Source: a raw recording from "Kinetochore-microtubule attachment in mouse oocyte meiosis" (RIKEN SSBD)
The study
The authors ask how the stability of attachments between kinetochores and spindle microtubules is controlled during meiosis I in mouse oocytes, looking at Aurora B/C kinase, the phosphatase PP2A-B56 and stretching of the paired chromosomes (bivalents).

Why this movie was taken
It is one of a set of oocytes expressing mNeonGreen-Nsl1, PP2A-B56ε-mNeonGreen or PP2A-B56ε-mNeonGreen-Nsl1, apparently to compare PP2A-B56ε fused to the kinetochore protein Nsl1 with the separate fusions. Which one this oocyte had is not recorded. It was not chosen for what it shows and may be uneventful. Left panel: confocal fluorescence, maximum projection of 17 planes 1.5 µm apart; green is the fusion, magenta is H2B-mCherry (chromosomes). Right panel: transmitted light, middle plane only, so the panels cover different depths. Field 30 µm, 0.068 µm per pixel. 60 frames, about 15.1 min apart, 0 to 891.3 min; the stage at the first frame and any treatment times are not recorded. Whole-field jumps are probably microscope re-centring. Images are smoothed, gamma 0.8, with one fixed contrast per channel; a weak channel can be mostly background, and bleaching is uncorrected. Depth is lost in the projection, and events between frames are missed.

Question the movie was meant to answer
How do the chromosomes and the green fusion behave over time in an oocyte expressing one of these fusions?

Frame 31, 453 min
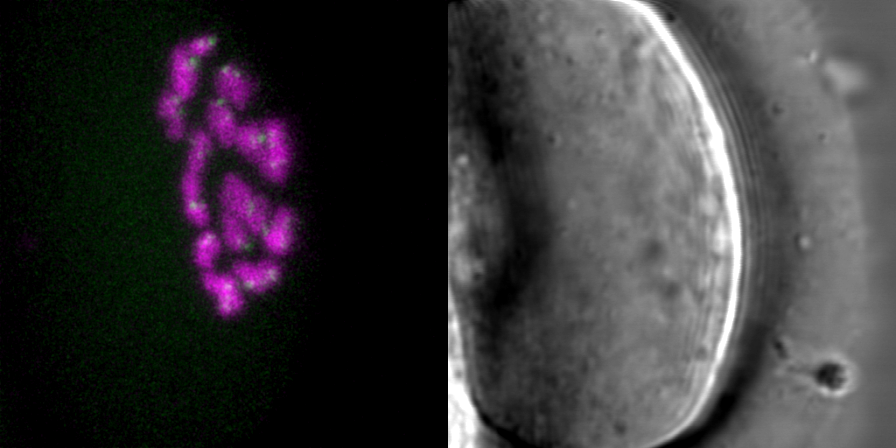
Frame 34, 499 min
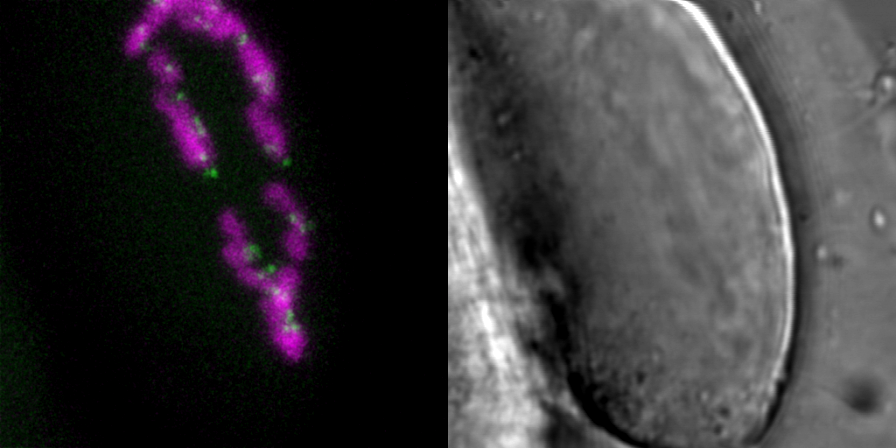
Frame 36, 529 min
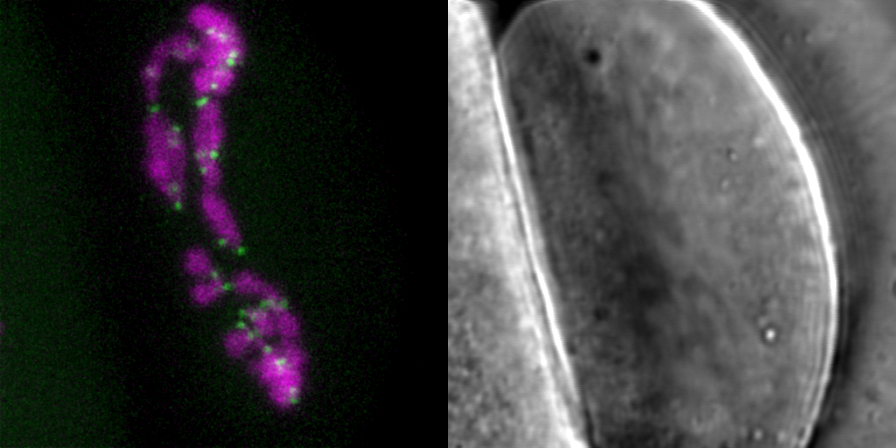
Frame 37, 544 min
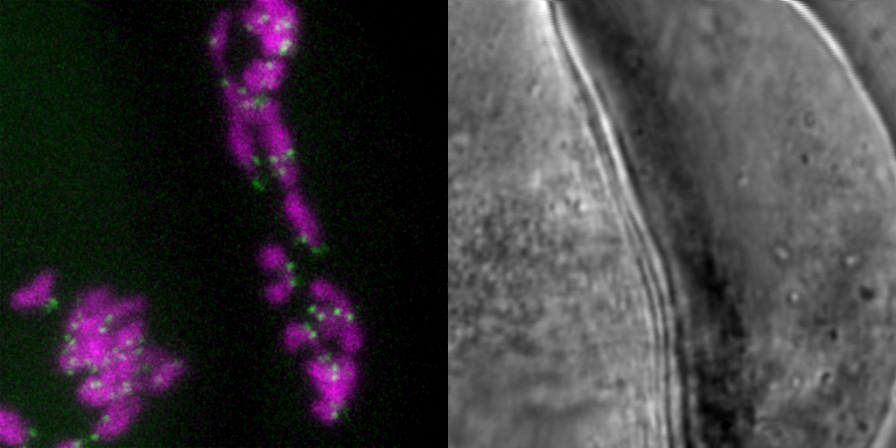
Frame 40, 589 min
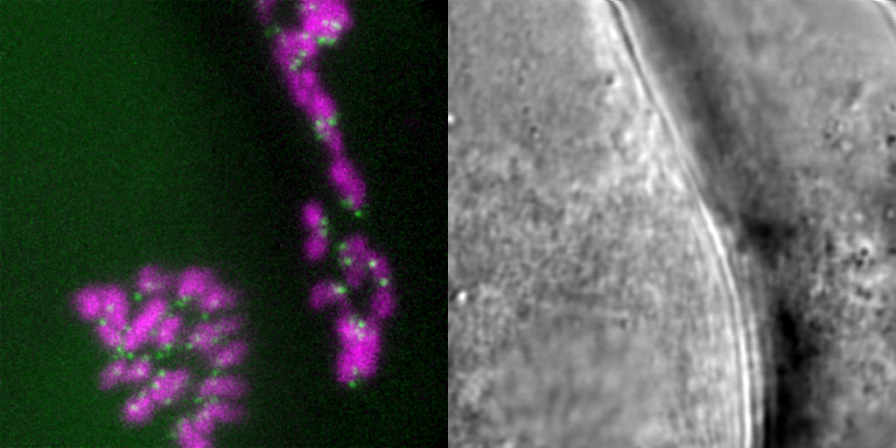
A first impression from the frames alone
Polar body kinetochores keep the fusion for hours after the soluble pool is gone. The compartment holds diffuse fusion at 438-453 min, yet by 770 min its cytoplasm is nearly dark beside bright ooplasm, while its kinetochores still carry clear dots until at least 861 min. This behaves like a natural washout experiment: a rapidly exchanging protein should fade from kinetochores as its soluble pool disappears. PP2A-B56 is generally recruited by reversible motif binding, whereas Mis12-complex subunits are structural. The retention therefore favours, by inference, a fusion containing Nsl1 over B56ε alone, a clue to the unrecorded construct. It cannot tell Nsl1 with phosphatase from Nsl1 alone. Exchange might also fall in a degenerating cell.

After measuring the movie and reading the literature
Polar body kinetochores keep label after cytoplasm empties
In one mouse egg, the free fluorescent fusion in the discarded first polar body faded below what the display can show by about 10.5 hours, yet its kinetochores stayed bright for about 4 more hours, until the polar body shrank and nearly all their signal vanished within one 15-minute interval.

What cannot be settled comes first. Only one polar body of the one that could be followed was seen; no identified B56ε-only oocyte, FRAP or unclipped stack was available. The reader's inference about the construct is therefore untested.

What is seen is real. After anaphase I the polar body holds chromosomes with clear kinetochore spots and a diffuse pool of the green fusion. The pool falls from 38 units at 453 min to 21 at 589 min and 0.3 at 634 min, against 0 in medium and about 95-250 in ooplasm of the same projection. This is earlier than the reader placed it. Kinetochores do not follow: median spot flux is still 10,000-14,000 at 740-861 min. Relative to H2B, spots are no dimmer at 770-876 min than at 453-529 min. Retention is not complete: summed flux falls 40% from 785 to 876 min.

The movie adds an ending. Between 876 and 891 min green over chromatin falls 92% while H2B falls 13%, in three of three chromatin regions. Blurring the earlier frame to the same H2B sharpness removes only 1% of total green and 36% of spot flux, so defocus does not explain it. The polar body is then shrunken and coarse. Release, proteolysis and quenching were not separated.

The projection did not create the contrast, since bright ooplasm lies beside the dark polar body, but the display did sharpen it. Values below the floor are lost; living ooplasm in other4 also reads median zero at f21-33 while its kinetochores stay bright. At 785 min the polar body cytoplasm is close to the floor, not clearly empty. "Below detection" is the widest safe wording.

The fading also goes with visible granules in the polar body, so it is not a clean washout. Slow exchange fits what is known: 20% of Dsn1 recovered in 300 s in chicken mitotic cells. Extending minutes to hours is inference, and I found no B56 exchange rate. The names of the other files list only Nsl1-containing fusions, so an Nsl1 anchor was already expected if this oocyte is from that session. The green distribution at the first frame is a separate construct lead.

No other movie follows a polar body for hours. The source paper was unavailable; its abstract does not mention polar bodies. Best reading: a slowly exchanging bound fraction largely persists in a dying polar body until it collapses. This is one case, close to known Mis12-complex stability; the final loss with H2B intact is the part worth checking in raw stacks.

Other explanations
1. A residual soluble pool below the display floor keeps an equilibrium with kinetochores (about 25%). For: signal near the floor at f53; in other4 living ooplasm reads median 0 at f21-33 while kinetochores stay bright. Against: spots did not dim in step with the pool, though high affinity would give that.
2. General arrest of exchange, ATP loss or cross-linking in a dying compartment, for any construct (about 15%). For: visible degeneration. Against: the late decline and the loss at f60 show it was not permanently fixed. Cannot be excluded.
3. Display, depth or bleaching artefact for the whole pattern (about 5%). Against: adjacent ooplasm is bright in the same projection and PB is in transmitted-light focus at f52-59. Clipping does exaggerate the "empty" cytoplasm.
4. Acid quenching of mNeonGreen: does not explain the free-pool loss, since spots in the same PB stay bright; it could contribute at f60 and was not tested.
5. B56ε alone held by BubR1 or shugoshin: not tested; disfavoured only by file names and prior knowledge of reversible motif binding.

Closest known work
Nearest, opened: PMC8942963, FRAP in chicken DT40 cells; Dsn1 of the Mis12 complex recovers only 20% in 300 s in mitosis. Same: slow exchange of a Mis12-complex subunit. Left as new: hours rather than minutes, a degenerating mouse polar body, and a final loss within one frame interval while H2B stays; one case.
PMC6398977 (opened): B56 isoforms at centromere and kinetochore; no text matched FRAP, photobleach or turnover, so no exchange rate for comparison.
PMC7363986 (opened): cites Yoshida et al. 2015 for PP2A-B56 in oocytes; the passages read do not concern polar bodies.
PMC3179692 (not opened, abstract): polar bodies designed for apoptosis; no kinetochore marker in the abstract.
PMC13336412 (not opened, abstract): endogenous MIS12 at mouse and human oocyte kinetochores; no turnover in the abstract.

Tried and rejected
- Display clipping as sole cause of the contrast with ooplasm: rejected by same-field ooplasm, but a sub-floor pool is not excluded.
- Defocus as cause of the f60 loss: rejected by the blur control.
- H2B bleed-through: rejected by f60.
- Frames 43-49 as real kinetochore loss: rejected, chromosomes leave the field and z window and spots return at f50.
- Is a one-frame fall unique to f60? Largest falls in spot/H2B were to 0.53 in other2 and 0.66 in other4. In other3 f29-31 the measure gave 0.12 and negative values; spots there are dim beside a bright green body and condensed chromatin, so the measure fails or a real dimming occurs at division. This does not support uniqueness.
- Other movies as construct controls: failed, identities unrecorded. At the first frame main and other4 have strong green on nuclear chromatin masses, while other2 and other3 have a nucleus darker than cytoplasm: a separate lead to two constructs, which does not name them.
- Transmitted-light texture as a timer: no clean step.

